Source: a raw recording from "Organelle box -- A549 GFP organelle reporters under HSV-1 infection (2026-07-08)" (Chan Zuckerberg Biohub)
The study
Live A549 human lung adenocarcinoma cells, each well carrying one GFP-tagged organelle marker, are left uninfected or infected with mCherry-tagged herpes simplex virus 1 at MOI 3 and imaged on a spinning-disk confocal. The collection lets organelles be compared with and without infection; with this marker there are 18 uninfected fields (wells A4, D4) and 32 infected fields (B4, C4).

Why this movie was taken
It is one field of the uninfected control. Four panels show the same field: top left, GFP-PEX3, marking peroxisomes (the archive's maximum projection, which may not span the cells' whole depth); top right, label-free phase, one plane; bottom left, the virus's mCherry channel, one plane, in which infected cells would be filled; bottom right, Hoechst (DNA), one plane. There are only 7 frames, at 0, 3, 6, 9, 12, 15 and 18 h after virus was added to the infected wells, so cells can move, divide or detach unseen between frames. Scale 0.351 µm per pixel. Fluorescence is reduced in size, shown at fixed contrast with gamma 0.7, and the brightest parts can saturate. Bleaching, drift and focus are not corrected. The field was not chosen for what it shows and may be uneventful.

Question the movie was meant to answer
Without virus, what do the peroxisome signal, nuclei and cell layer do over 18 h, if anything changes?

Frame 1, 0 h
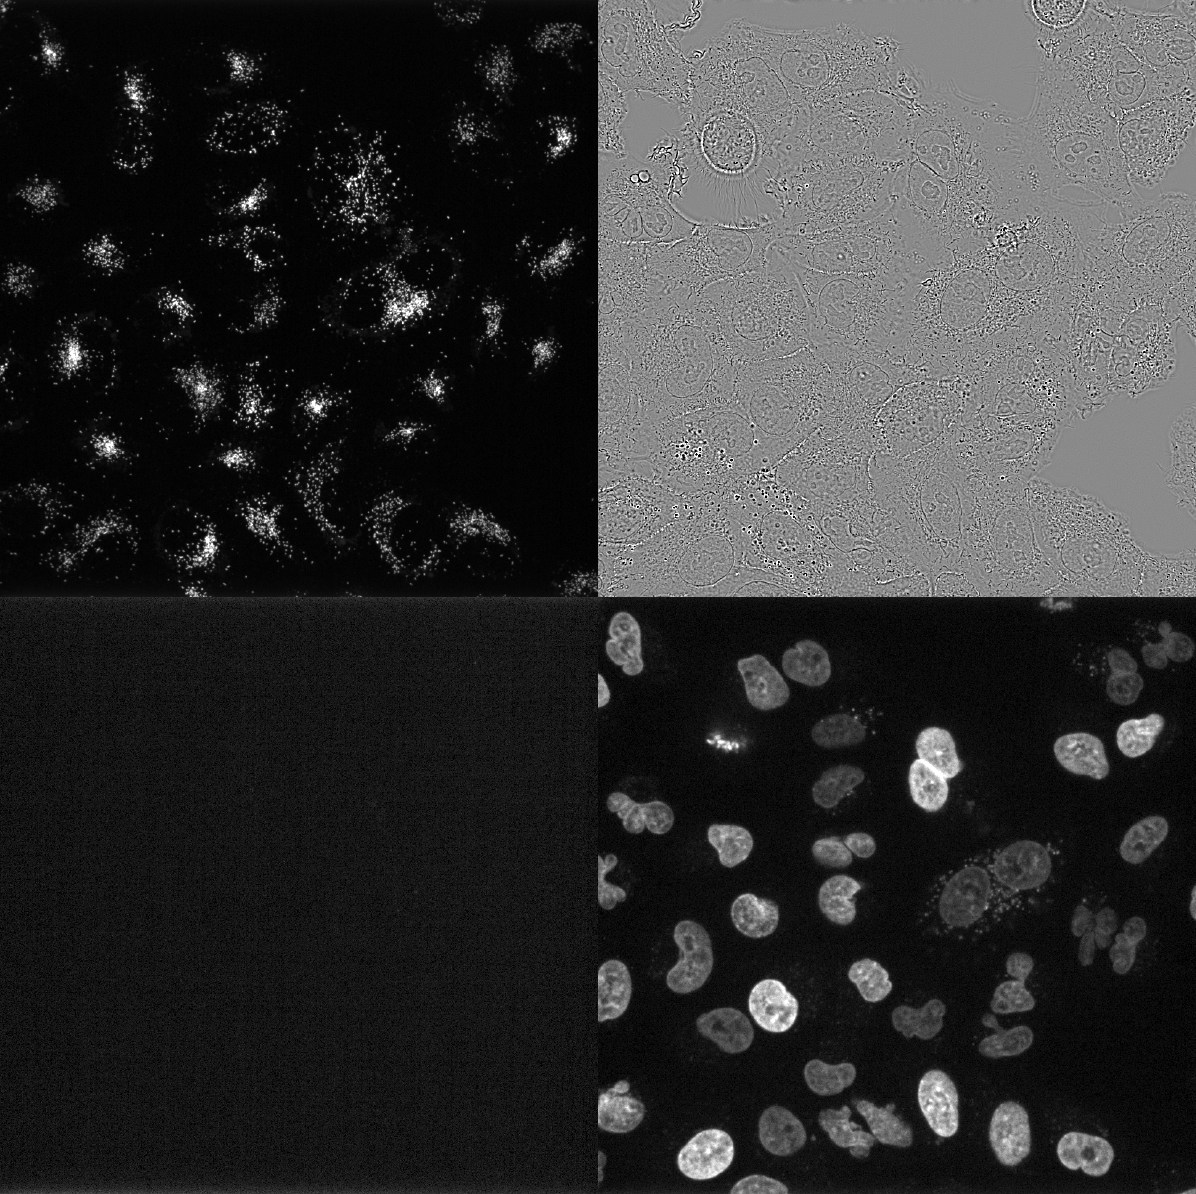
These A549 cells, derived from human alveolar epithelium, spread as a flat sheet and carry GFP-PEX3 on their peroxisomes. PEX3 is the membrane anchor that receives PEX19 and its cargo, so it helps build peroxisomal membranes. From other work, peroxisomes shorten very-long-chain fatty acids, make ether lipids, degrade hydrogen peroxide and host the antiviral adaptor MAVS; HSV-1 can increase their biogenesis [PMC9366835] and, at high MOI, blunt that signalling [PMC5320731]. This uninfected well shows what they do without the virus, and the empty mCherry channel fits that.

The sheet is nearly continuous, with a few cell-free gaps, about an eighth of the field, that still allow spreading. Most cells gather their peroxisomes into a dense cluster beside the nucleus, probably by microtubule transport toward the centrosome, while others scatter them as separate puncta through the cytoplasm. The cells are cycling: one has rounded up on retraction fibres with its chromosomes condensed into a metaphase-like plate seen edge-on, and a second, cut by the upper edge of the field, is also round with condensed chromatin. In both, the peroxisomes appear dispersed.

Many interphase nuclei are notched or lobed, and Hoechst brightness differs widely, reflecting DNA content, dye uptake or focal plane. A few dimmer nuclei are ringed by cytoplasmic Hoechst puncta, possibly dye trapped in lysosomes; the frame cannot identify them. So nuclear irregularity and uneven peroxisome distribution already exist without virus.

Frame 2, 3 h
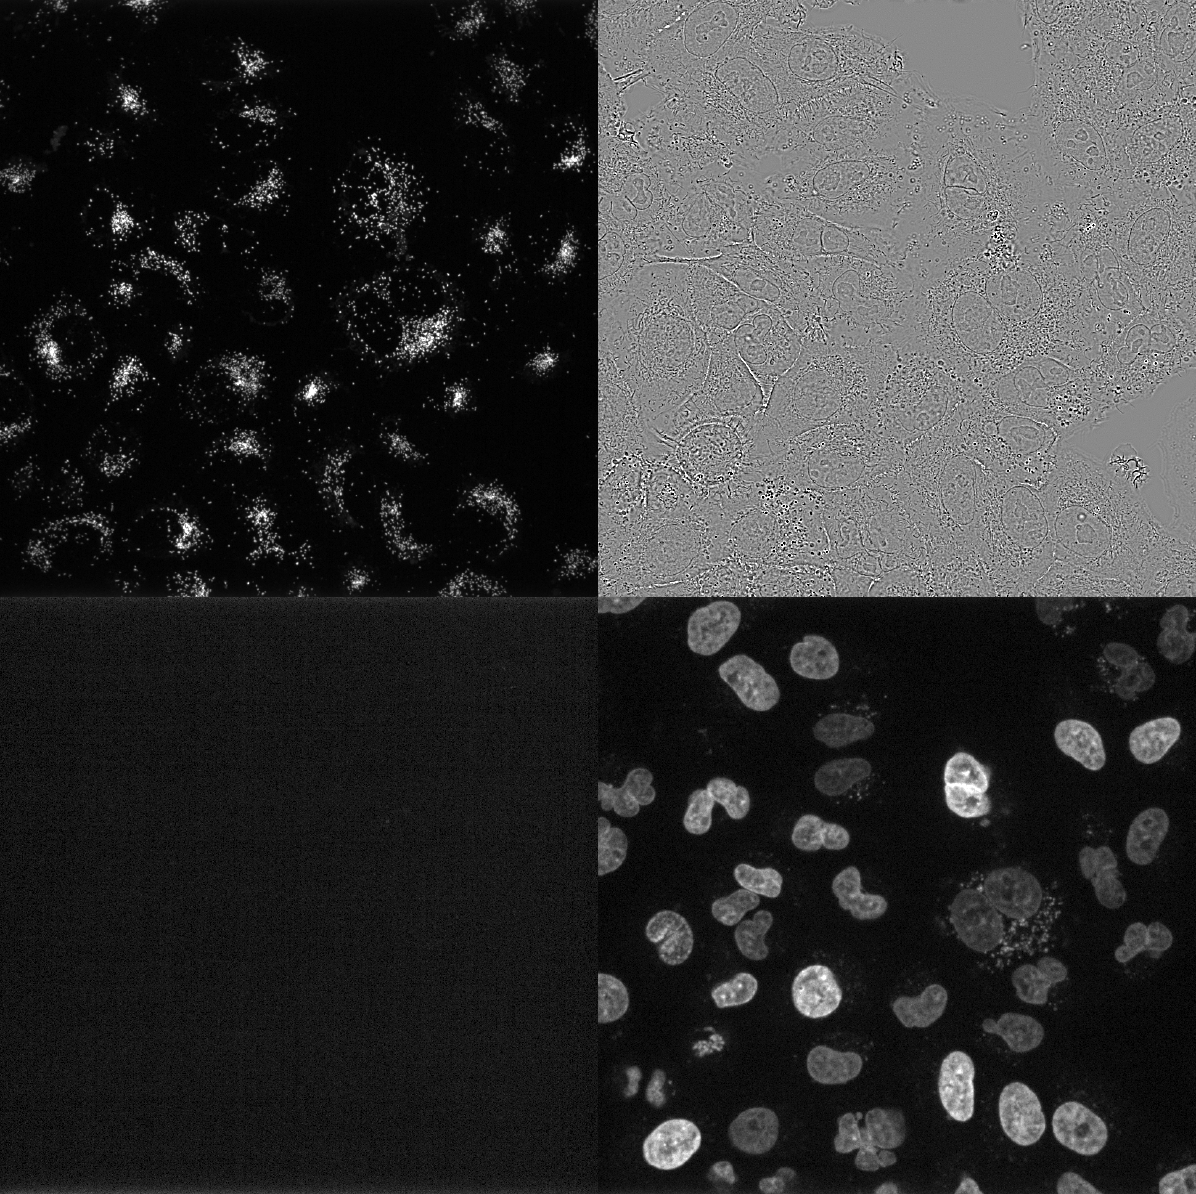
The sheet keeps cycling and spreading. Neither cell rounded at 0 h is still round. About 20 µm from the metaphase cell's old position lie two touching nuclei, probably its daughters, although division itself fell between frames. They share one peroxisome cluster, lying in the angle between them, so they could be daughters facing each other or one cell that has not finished cytokinesis. At the upper edge, a dim interphase nucleus with gathered peroxisomes now lies near the other rounded cell's place. Toward the lower left, another cell has rounded up, its chromatin condensed into clumps as in prometaphase. Its peroxisomes lie scattered, where its likely precursor held a tight cluster. That fits mitotic loss of the interphase microtubule array, which would release peroxisomes for sharing between daughters. A close pair of small, compact nuclei beside it probably marks another recent division.

Cells have advanced into the gaps on both sides of the field, shrinking the cell-free area from about 13% to 8%. The large cell with two dim nuclei is probably binucleate, because one peroxisome field surrounds both. Its Hoechst puncta now gather on the peroxisome-rich side, as expected if both organelle populations follow the same microtubules. Elsewhere, peroxisomes stay perinuclear, without a sheet-wide change.

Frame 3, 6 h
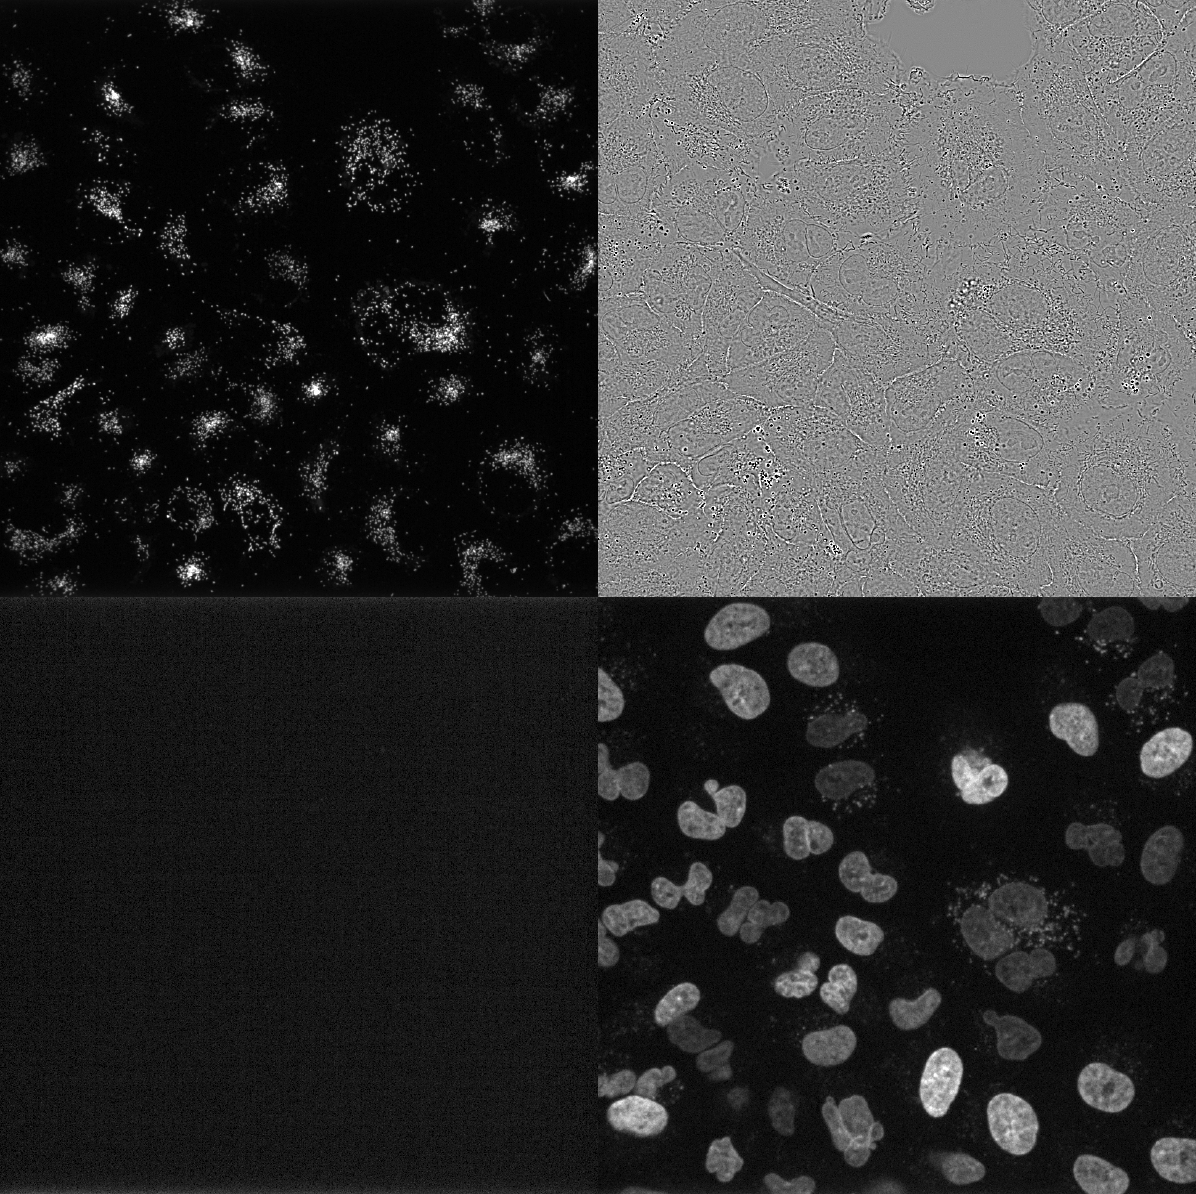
The sheet is still dividing and closing its gaps. The cell caught condensing at 3 h has probably completed mitosis: two dim interphase nuclei now sit near its former position, with compact peroxisome clusters beside them. That supports dispersal at mitosis followed by regathering, probably as each daughter rebuilds its microtubule array. Two smaller, lobed nuclei have also replaced one large, bright, round nucleus in the middle of the layer. It was probably a G2 cell, and each apparent daughter has a cluster nearby, although neither division was seen directly.

Cells have covered the right-hand gap and narrowed the upper one, leaving under 3% of the field bare. At the upper gap, a spreading cell's peroxisomes shift toward its free edge more than its two bright nuclei do. These nuclei, outlined separately in phase at 0 and 3 h, now overlap.

The large cell's two dim nuclei remain together, supporting binucleacy. Its Hoechst puncta now surround both while its peroxisomes stay concentrated on one side, weakening the earlier suggestion that shared microtubules position both. The mCherry channel stays empty, so these changes belong to normal cell behaviour.

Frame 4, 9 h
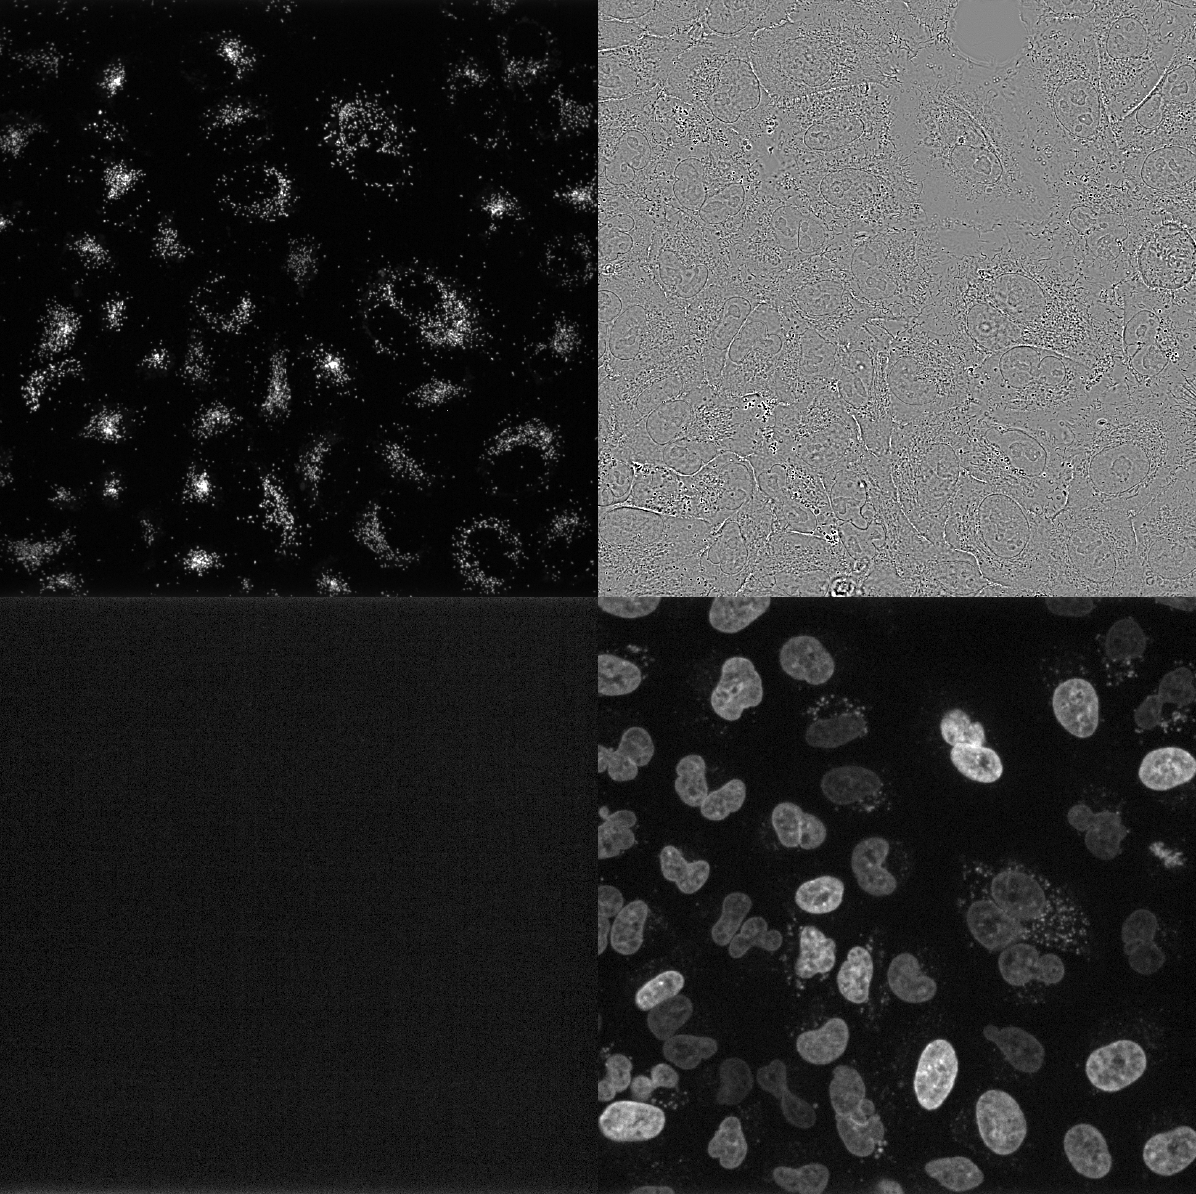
Without virus, the layer keeps dividing and spreading. Near the right edge another cell has entered mitosis: it has rounded up, its chromatin is condensed into a ragged, plate-like mass, probably at prometaphase or metaphase, and its peroxisomes are dispersed puncta. This further rounded cell with scattered peroxisomes strengthens the link between dispersal and mitosis.

Cells have narrowed the upper gap to less than half its 6 h area. The spreading cell below it has moved its two bright nuclei toward the gap along with its peroxisomes, so the earlier offset probably reflected lagging nuclei. The nuclei, overlapping at 6 h, again lie end to end as at 0 h. They have changed position within one peroxisome field, which suggests a binucleate cell and not a nucleus newly dividing or constricting.

The two apparent daughters in mid-layer have larger nuclei, with peroxisomes flanking the outer side of each, consistent with G1 growth. Toward the lower right, peroxisomes that were one-sided now encircle a nucleus. In the binucleate cell with dim nuclei, Hoechst puncta again favour the peroxisome-rich side, so their overlap varies over time and cannot settle whether they share microtubules.

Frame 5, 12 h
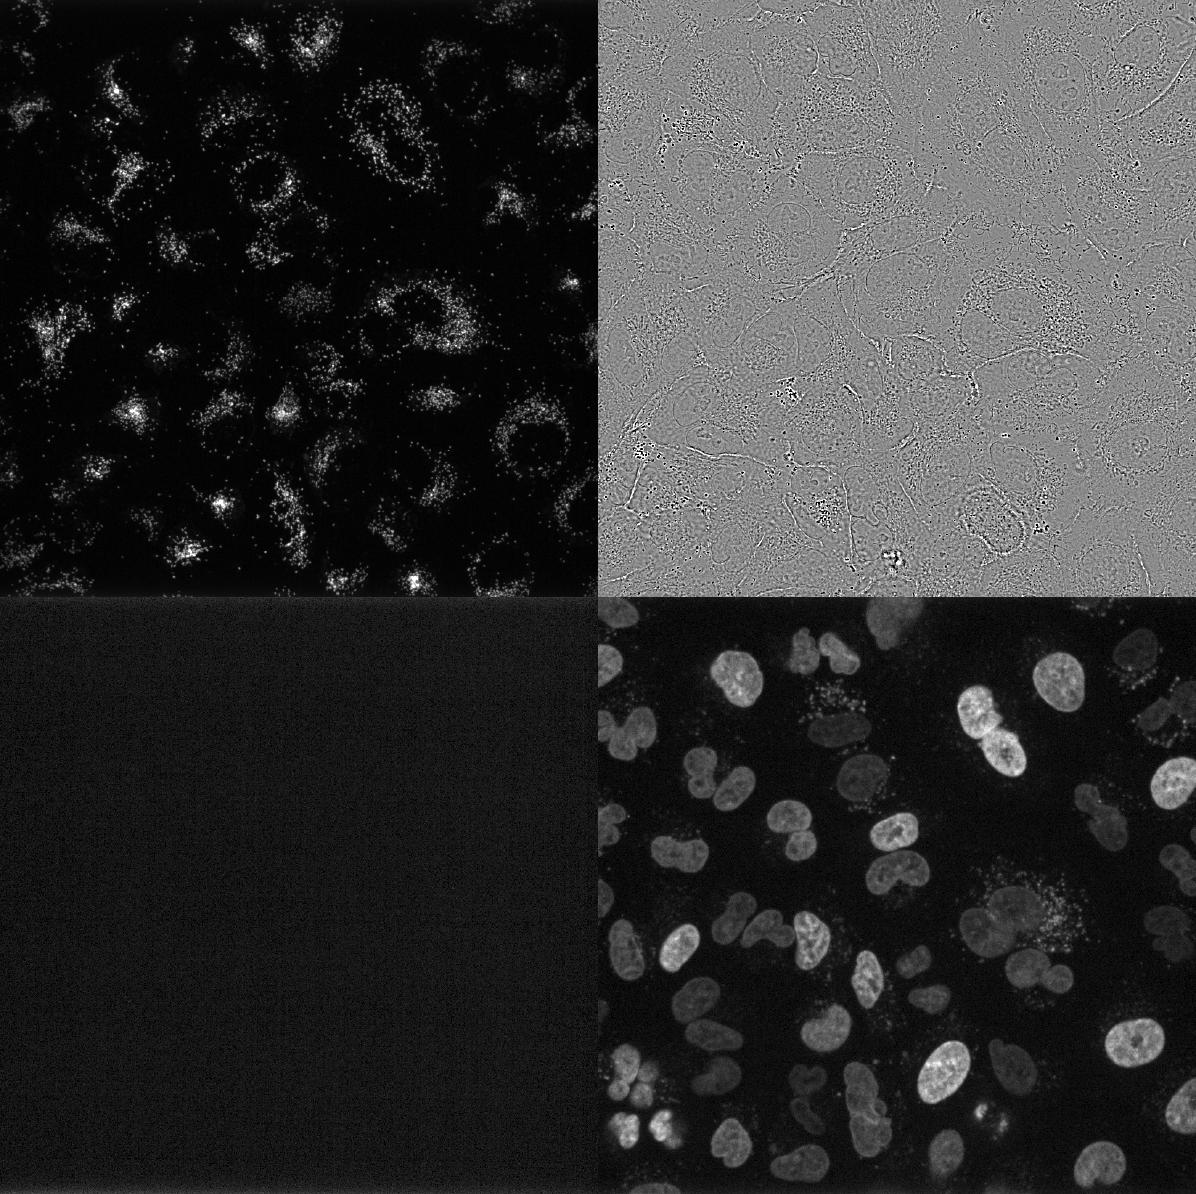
The uninfected layer has gone through a burst of divisions and closed its last clear gap. Three single nuclei have each been replaced by a smaller pair, near the top, mid-layer and at lower left; these are probably daughters, though division fell between frames. The mid-layer parent's tight peroxisome cluster is now loose puncta around the new nuclei, so regathering may lag behind nuclear reformation. By contrast, the cell rounded at 9 h has probably finished mitosis: a lobed interphase nucleus, or two overlapping, lies near its old position, beside a compact cluster.

Toward the lower right, another cell has rounded up and its peroxisome crescent has become scattered puncta. Only small, bright chromatin patches show, probably because most chromosomes lie outside the single Hoechst plane; mitosis fits better than death, but its stage is unclear.

The spreading cell's bright nuclear bodies look more distinct, yet one peroxisome field surrounds both, favouring one binucleate cell over two daughters.

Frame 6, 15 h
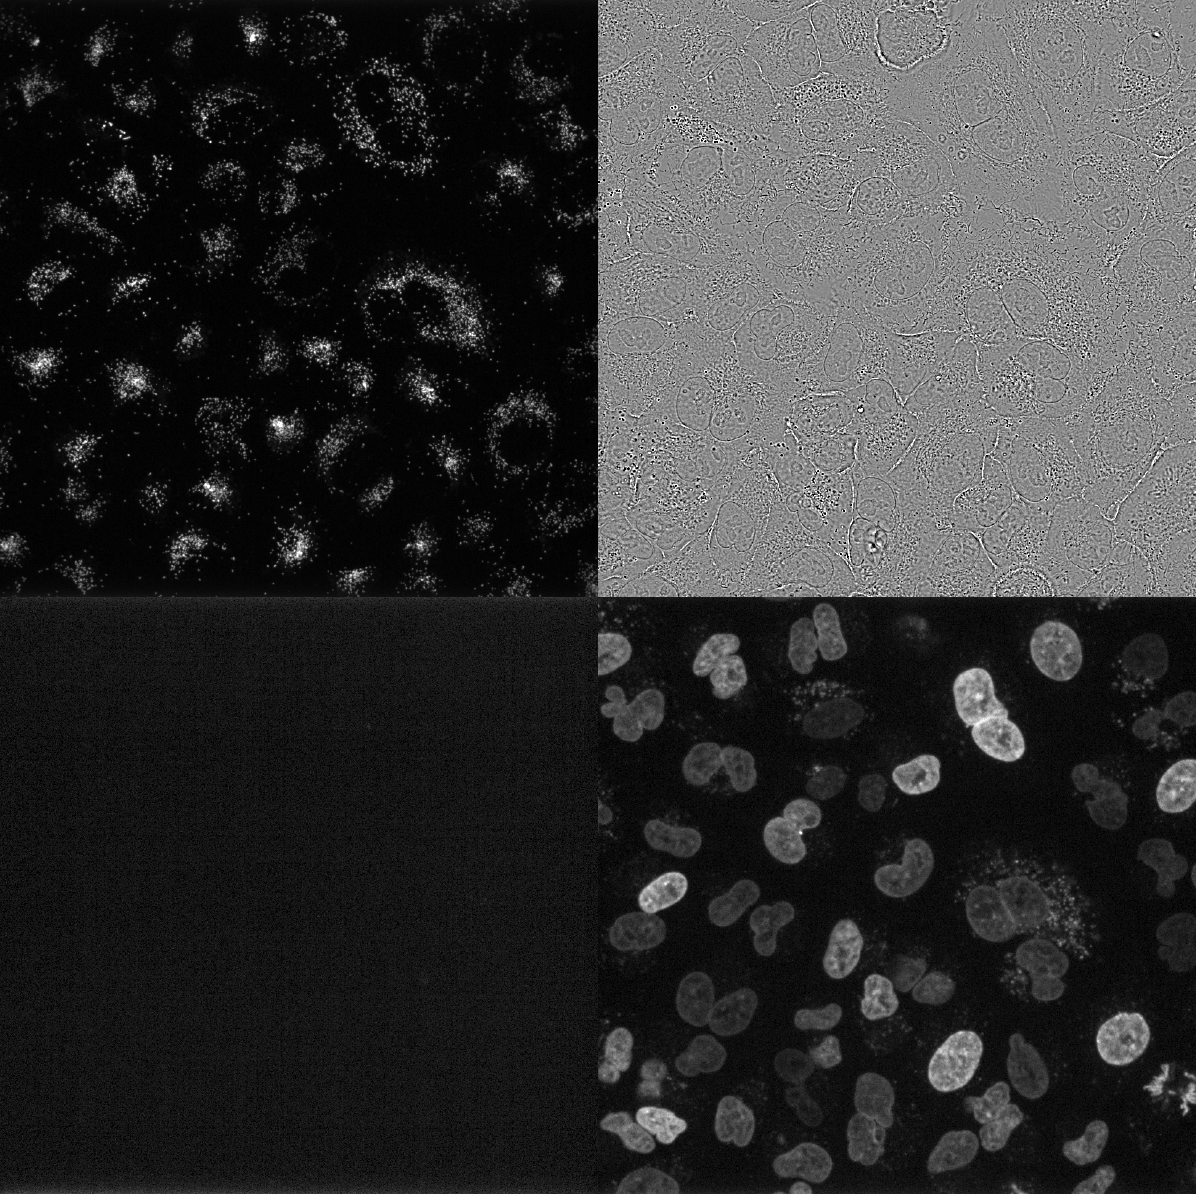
Without virus, the now-closed layer keeps dividing, so confluence has not yet stopped the cycle. The lower-right cell that showed only chromatin patches at 12 h has flattened, and two lobed interphase nuclei lie near its place, supporting mitosis over death. Several single nuclei elsewhere now have smaller pairs in their place. Near the upper middle, one peroxisome ring has become two groups, one beside each dim apparent daughter, as expected if dispersal shares the organelles out.

Three more cells have probably entered mitosis. At the right edge, chromatin has condensed into ragged clumps around a clearer centre, probably a prometaphase rosette, though the field edge cuts it and early anaphase is possible. At the top, a cell has rounded up with its chromatin mostly outside the Hoechst plane. In both, gathered peroxisomes have loosened into puncta. A third, rounded and mostly beyond the lower edge, shows a bright strip of apparently condensed chromatin with small puncta beside it.

The mid-layer pair with loose puncta at 12 h now has a compact cluster beside each nucleus, suggesting that regathering can lag behind nuclear reformation. One peroxisome field still surrounds the spreading cell's two bright nuclei, again favouring binucleacy.

